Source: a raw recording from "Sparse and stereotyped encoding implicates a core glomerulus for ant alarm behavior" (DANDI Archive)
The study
The authors image odour-evoked calcium in the antennal lobe, the brain's first smell centre, of living clonal raider ants (Ooceraea biroi). They ask how alarm pheromones and general odorants are represented across glomeruli, and how alike this is between individuals.

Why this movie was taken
It is one of many recordings, each of one odour in one ant; this one belongs to the general odorant set (paraffin oil is the negative control). A 60-day-old transgenic worker (ObirOrco-QF2, 15xQUAS-GCaMP6s, ie1-DsRed) received 48% ethylpyrazine from 2.3 to 7.3 s. GCaMP6s in olfactory sensory neuron axons brightens as calcium rises. Right antennal lobe; up is lateral, right is anterior, though the picture may be rotated or mirrored. Left panel: fluorescence, dim planes brightened. Right panel: largest rise over the first two volumes (dF/F) among the planes, black to white; falls are not shown, and movement or depth drift can cause speckle, patches or bright edges. Both are maximum projections of 8 of 33 planes, 15 µm apart, 35-140 µm deep, so depth is lost and tissue between planes is missed. Sideways movement was corrected per plane; bleaching was not. 40 volumes at 0.83 per second, 0 to 47.18 s; 0.385 µm per pixel.

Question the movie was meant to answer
Does fluorescence in the antennal lobe change around the ethylpyrazine stimulus, and if so where, when and for how long?

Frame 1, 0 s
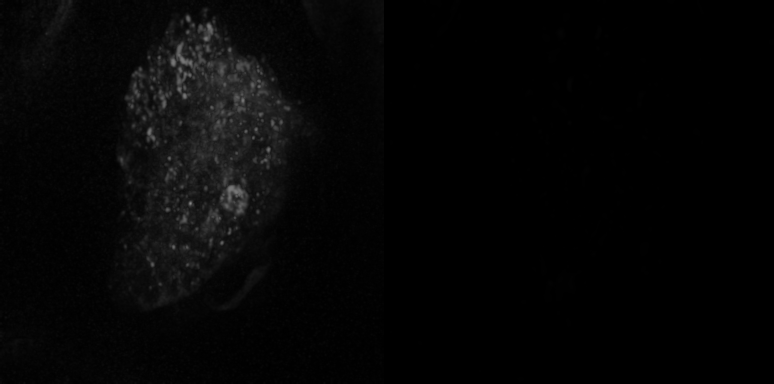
The olfactory sensory neurons are in their pre-stimulus state, with 2.3 s to go before ethylpyrazine arrives. Their cell bodies sit in the antenna, and their axons end here in the antennal lobe. From work in insects, each neuron typically expresses one tuning receptor together with the co-receptor Orco, and neurons sharing a receptor converge on the same glomerulus, so an odour's identity becomes a spatial pattern of active glomeruli. Clonal raider ants have about 500 of them. Odour binding opens the receptor channel, the neuron spikes, and calcium enters its axon terminals, where GCaMP6s reports it. The experiment asks which terminals this pyrazine recruits, and for how long; related pyrazines serve as pheromones in some other ants.

At rest, GCaMP6s already outlines the lobe as an elongated mass of neuropil, since the sensor glows weakly at basal calcium. Fine puncta are scattered through it, probably axonal swellings or sensor-rich or autofluorescent granules, and one rounded cluster stands out, perhaps a single glomerulus with dense expression. This brightness reflects sensor amount as well as calcium, so it does not imply activity. The dF/F map is almost blank, but this volume helps define the baseline, so that silence is partly built in.

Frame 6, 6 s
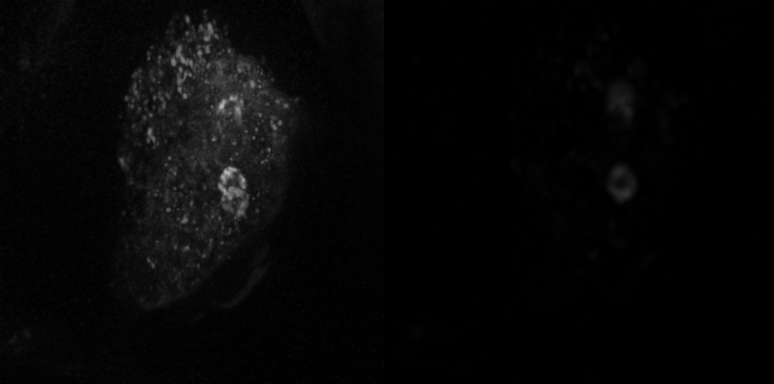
Ethylpyrazine is now driving a small set of sensory neurons. Next to the glomerulus that was already bright, a second one begins to glow faintly at about 4 s, is strong by 5 s and is still climbing at 6 s, about 40% higher in dF/F, so calcium is building in its axon terminals. A further site, away from this pair, is only hazy at 5 s and forms a bright arc by 6 s. Its lag could reflect a less sensitive receptor or slower calcium build-up, though each volume takes 1.2 s, so the difference is coarse; in another ethylpyrazine trial of this ant both sites rose strongly in the same volume, so the order may not be a fixed property. Puncta elsewhere largely stay in place, which argues against drift.

The first responder rises as a ring with a dim core, suggesting that its terminals crowd the glomerular rim, as in honeybees (PMC4148592). The resting-bright neighbour barely registers in dF/F, supporting dense sensor or high basal calcium there rather than a response to this odour. Most of the lobe stays near baseline: the code is sparse so far, with odour still flowing.

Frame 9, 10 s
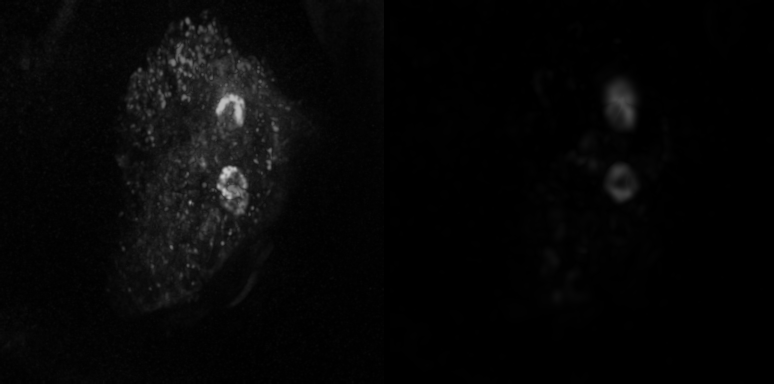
The odour was switched off at 7.3 s, yet calcium in the responding sensory axons has not fallen by 10 s. The later site has kept climbing: its arc thickens and brightens sharply from 6 to 8 s, then holds, overtaking the first responder in dF/F by 8 s. The first responder's ring also gains, by about 30% from 6 to 7 s, and then nearly levels off, while its resting-bright neighbour still barely registers.

The persistence probably combines slow GCaMP6s decay with odour lingering in the delivery line or antennal sensilla, and perhaps continued firing; calcium alone cannot separate these. The open arc suggests that terminals in this glomerulus also crowd the rim, or that the plane cuts it obliquely.

The dF/F patch extends beyond the arc, with a hazier part strengthening by 10 s, possibly the same glomerulus in another plane or an adjacent one. A much fainter patch beside the first responder, toward the middle of the lobe, climbs from about 20% at 6 s to 75% at 10 s. It may be a weaker response, easily missed beside such strong sites, though small changes in puncta mean that slight depth drift could contribute to it and probably causes the remaining speckle. The code remains sparse.

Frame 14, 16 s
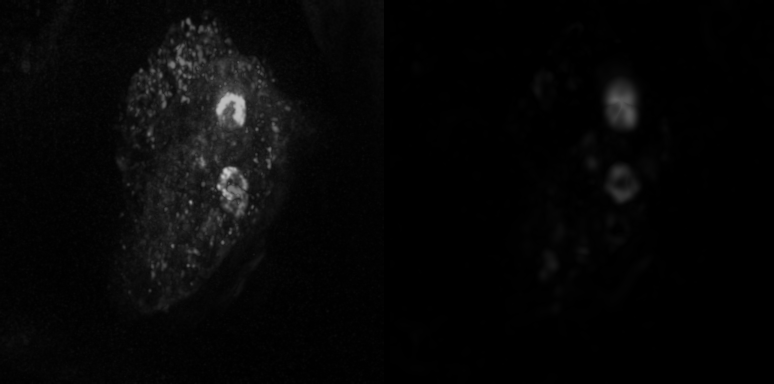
Both responding glomeruli keep their calcium almost 9 s after odour offset, and the later one is still gaining. Its arc thickens and brightens slowly, by roughly half from 10 to 16 s, far more gently than its 6 to 8 s climb, while the hazier part beyond the arc gains a little and then levels off. The first responder's ring is dimmer and patchier in some volumes and recovers in others; these swings come with shifting puncta, so they do not show that its calcium is falling.

Slow GCaMP6s decay alone cannot produce a continued rise, so the later axons may still be firing, perhaps because pyrazine lingers at the antenna. If both sensory populations see the same residual odour, the difference would come from the receptors or neurons: affinity, adaptation or presynaptic inhibition. Depth drift could also thicken the arc.

Most faint rings and patches elsewhere in dF/F come and go with the puncta and do not establish new recruitment. The faint patch beside the first responder is steadier, between about 50 and 100% throughout, so a weak third response is possible. The strong response remains confined to two sites.

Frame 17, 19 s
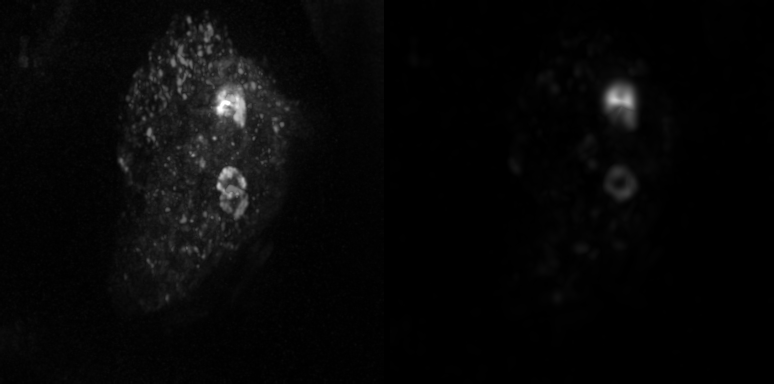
Calcium stays high in both responding glomeruli about 11 s after odour offset, but the antennal lobe has now probably shifted in depth, so brightness no longer tracks calcium cleanly. From 16 to 17 s the later glomerulus gains moderately on its hazier side and little else changes. By 18 to 19 s its open arc has become a compact bright mass, and its dF/F climbs steeply on one side, by more than half again, while the opposite side hardly changes. Puncta rearrange across the lobe at the same time. Such coordinated change fits planes sampling new levels better than a fresh burst of firing, though some real rise cannot be excluded.

The first responder's ring remains well above baseline and is not declining. Its resting-bright neighbour now resolves as a second ring yet still barely registers in dF/F, so the two are probably separate glomeruli, only one of which is clearly responding.

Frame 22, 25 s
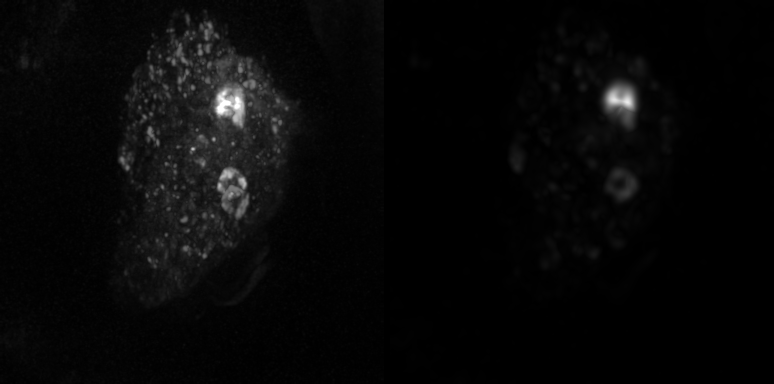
Neither population of sensory axons has moved clearly back toward rest almost 18 s after odour offset. The first responder's ring in dF/F wavers by about a tenth but at 25 s lies within a few per cent of its 19 s value, so no clearance of calcium is evident yet. The later glomerulus holds its high signal and is brighter still by 25 s, by roughly a sixth, with its bright core filling in; its partly dim side stays dim. Lingering pyrazine, sustained firing or slow calcium removal could hold both up, but the lobe's depth is still changing, so neither slope is a clean measure of calcium.

A faint patch at the lobe margin opposite the responders appears abruptly at 19 to 21 s and then persists. It arrives more than 10 s after the odour ended, as the puncta rearrange, and in another trial of this ant a bright structure already sits at about this margin before any odour. Tissue moving into the sampled planes is therefore the likelier cause, though a weak late response cannot be excluded. The resting-bright neighbour still barely registers in dF/F.

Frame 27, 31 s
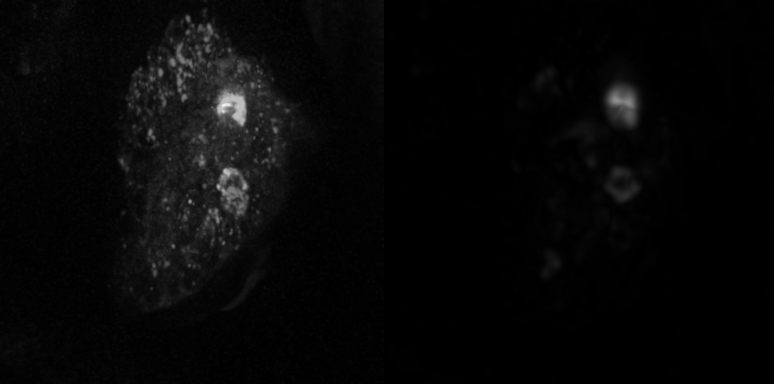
Calcium stays raised in both responding glomeruli almost 24 s after odour offset, and the lobe's movement now gives a cleaner view of it. From 25 to 29 s the later glomerulus gains roughly another tenth, its brightest part reaching the top of the dF/F scale, while the first responder's ring dims by about a tenth. At 30 to 31 s the later glomerulus's dF/F drops steeply and its formerly dim side becomes more even with the rest. The patch at the opposite margin fades at 30 s and is essentially gone by 31 s. Puncta return in the same volumes to an arrangement much closer to that before and during the odour, so a change of sampled level explains these sudden losses better than calcium clearance does.

With depth nearly matched, the later site at 31 s still shows more than twice its 7 s dF/F, so its calcium has probably persisted in earnest. The first responder's ring looks broader but is about a quarter weaker than at 7 s, which fits partial clearance from these terminals. The faint patch beside it, toward the middle of the lobe, keeps about 80% dF/F at this depth, so a weak third response is likely. Other new faint patches at 31 s remain suspect.

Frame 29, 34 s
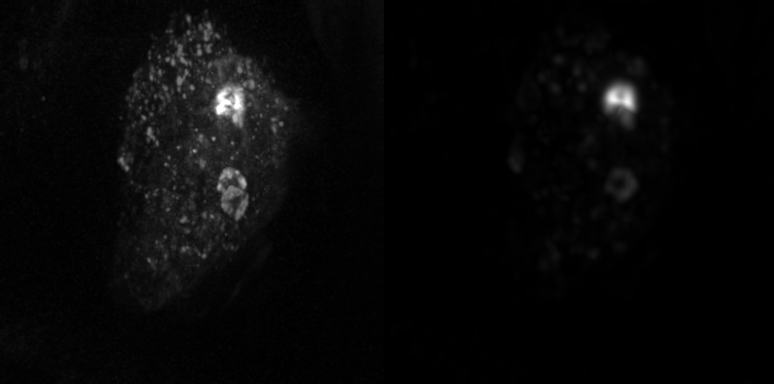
Sensory axons in both responding glomeruli still hold calcium above baseline almost 27 s after odour offset, while the lobe moves back toward the depth it had between 25 and 29 s. From 31 to 33 s the later glomerulus recovers a little. By 34 s its dF/F rebounds sharply on its brighter side while the opposite side dims again, much as before 30 s. Puncta rearrange and the patch at the opposite margin returns in the same volume.

Calcium should not drop and recover in such step with tissue position, so reversible movement, perhaps from muscle or gut activity, is the simplest explanation.

The first responder's ring hardly changes and stays clear. Its neighbour is now sharply outlined yet nearly absent from dF/F, strengthening the case that these are separate glomeruli and only one responds to ethylpyrazine.

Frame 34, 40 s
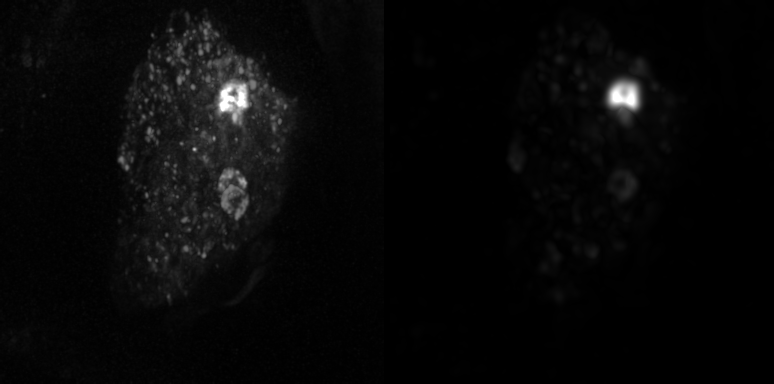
Sensory axons in the two responding glomeruli stay far apart in their recovery: 33 s after odour offset the later one is still gaining signal while the first responder drifts slightly toward rest. The first responder's ring is nearly level to 39 s and about a tenth lower at 40 s, still clear; partial calcium clearance would fit, though depth could contribute. The later glomerulus brightens gradually to 38 s, then steps up at 39 to 40 s, its bright part shifting and its fainter tail shrinking as the puncta move, so movement probably explains that step. Overall its signal grows by about a quarter from 34 to 40 s, and more than this may be hidden because its core exceeds the top of the dF/F scale.

A signal this long outlasts GCaMP6s decay by far, leaving lingering pyrazine, continued firing or slow calcium removal. Drift may inflate it too, because the baseline came from a different level of tissue.

The faint patch beside the first responder falls from about 60% to 30% between 36 and 38 s, either a weak response fading or a change of level. The opposite-margin patch hardly changes; drift remains likelier for it, given its loss at 31 s, but a weak response is possible.

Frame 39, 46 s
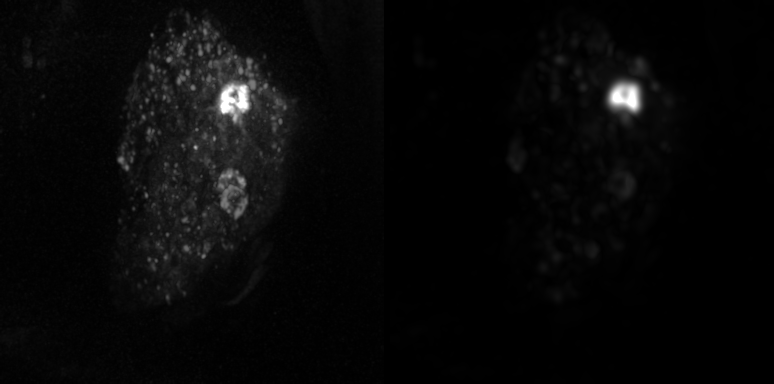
The first responder continues its slow return toward rest, while the later glomerulus still shows no recovery 39 s after odour offset. The tissue is steadier now, with most puncta holding their places, and the first responder's ring in dF/F fades slightly from 40 to 46 s into a faint, uneven crescent, about 40% below its 11 s peak. Its resting-bright neighbour keeps nearly the same fluorescence, so bleaching alone is an unlikely cause, and falling calcium in the first responder's axon terminals becomes the better explanation. The later glomerulus stays high, its hazy extension dimming only slightly at 46 s; because its core lies beyond the top of the dF/F scale, a true plateau cannot be told from a slow change.

Ethylpyrazine thus evoked convincing calcium rises in two sites among the sampled planes: one starting at about 4 s and partly recovered, the other clear by 6 s and still high near the recording's end. Lingering odour, sustained firing or slow calcium removal could maintain the second, with drift altering its apparent size. The faint opposite-margin patch persists and is probably drift. Solvent and airflow are unlikely causes of the strong rises: isopropanol given to this ant raised the first site only by about 30% and the second by less than 20% by 11 s, though both already glowed brightly before that trial, which compresses dF/F.

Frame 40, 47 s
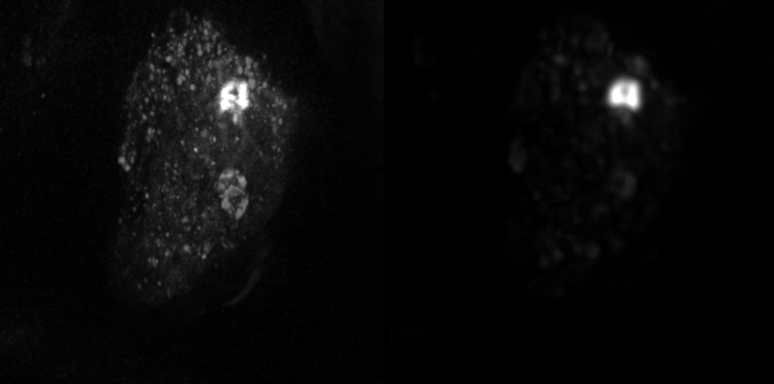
The sensory axons change little in this last volume, so the recording ends with one glomerulus still at its highest level and the other only partly recovered. Almost 40 s after odour offset, the later responder stays intensely bright, its core beyond the top of the dF/F scale, and the first responder keeps the faint, uneven crescent it had at 46 s. Its resting-bright neighbour is again nearly absent from dF/F.

The later glomerulus regains brightness as its outline shifts slightly, so its small dip at 46 s was probably movement or flicker, not calcium clearance. The opposite-margin patch is unchanged and still unproven.

Because neither site reaches baseline, the movie gives only a minimum duration for both responses. A longer recording, with a measure of odour at the antenna, would be needed to tell lingering pyrazine from sustained firing or slow calcium removal.

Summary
Olfactory sensory neurons carry odour information from the antenna into antennal lobe glomeruli. Ethylpyrazine presumably opens receptor–Orco channels, the neurons fire, and calcium entering their axon terminals brightens GCaMP6s. At 0 s the sensor outlined the resting lobe, with one glomerulus already bright. During the odour (2.3 to 7.3 s), axons in a neighbouring glomerulus began to brighten at about 4 s, formed a clear ring by 5 s and climbed until about 7 s. A second, separate site was hazy at 5 s, clear by 6 s and climbed steeply to 8 s, overtaking the first.

After odour offset the two diverged. The first responder held near its peak to about 25 s, then declined to a faint crescent, about 40% below peak, by 46 to 47 s. The later responder kept gaining signal to about 40 s and stayed high to the end, its core exceeding the top of the dF/F scale from about 27 s except around 30 to 33 s. Tissue shifted in depth around 18 to 19, 30 to 31, 34 and 39 to 40 s, changing apparent shapes and intensities, so fine steps in the time courses are unreliable. A faint patch beside the first responder, toward the middle of the lobe, rose from 6 s to 75 to 100% and faded after 36 s; it is probably a weak third response. The rest of the sampled lobe showed none that is convincing.

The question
The movie answers partly. Fluorescence clearly rises around the stimulus in two glomerular sites, and the 4 to 8 s frames establish where and when, to within about one 1.2 s volume. Duration is only a minimum: the first responder is partly recovered and the later one still bright at 47 s, almost 40 s after offset. At 31 s the lobe briefly returned close to its early depth; there the later site still showed more than twice its 7 s dF/F and the first about a quarter less, so persistence and partial recovery are not just drift. The later site's size and late growth remain uncertain because of depth movement and the saturated scale. A faint patch at the opposite margin, visible from about 19 to 21 s except near 31 s, is probably drift. Gaps between planes could hide other responders. Another ethylpyrazine trial of this ant repeated both sites and the later one's persistence. Isopropanol in the same ant raised the first by only about 30% and the second by less than 20% in the first 11 s, though from a bright baseline, so solvent or airflow alone is an unlikely cause.

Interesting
The two glomeruli recover differently. Their receptors may release pyrazine or adapt at different rates, or their terminals may differ in inhibition or calcium removal. Prolonged calcium after odour offset also occurs in fly sensory axons (PMC5960692). I am fairly confident of the divergence, which the repeat trial shares, but not of its cause. Trials at several concentrations, with odour measured at the antenna and antennal recordings, would help.

The first responder lights as a ring with a dim core, as in the 16 and 25 s frames. Sensory terminals may crowd the rim, as in honeybees (PMC4148592), leaving the core to other neurons. I am moderately confident; finely spaced planes, or labelled sensory axons with synaptic staining, could test this.

The resting-bright neighbour barely registers in dF/F. It may hold more sensor or autofluorescent material, or have high basal calcium from spontaneous firing that compresses dF/F. I am confident it shows little rise, but unsure why it is bright. GCaMP immunostaining, calcium-lifetime imaging, silencing the antennal input and other odours would separate these.

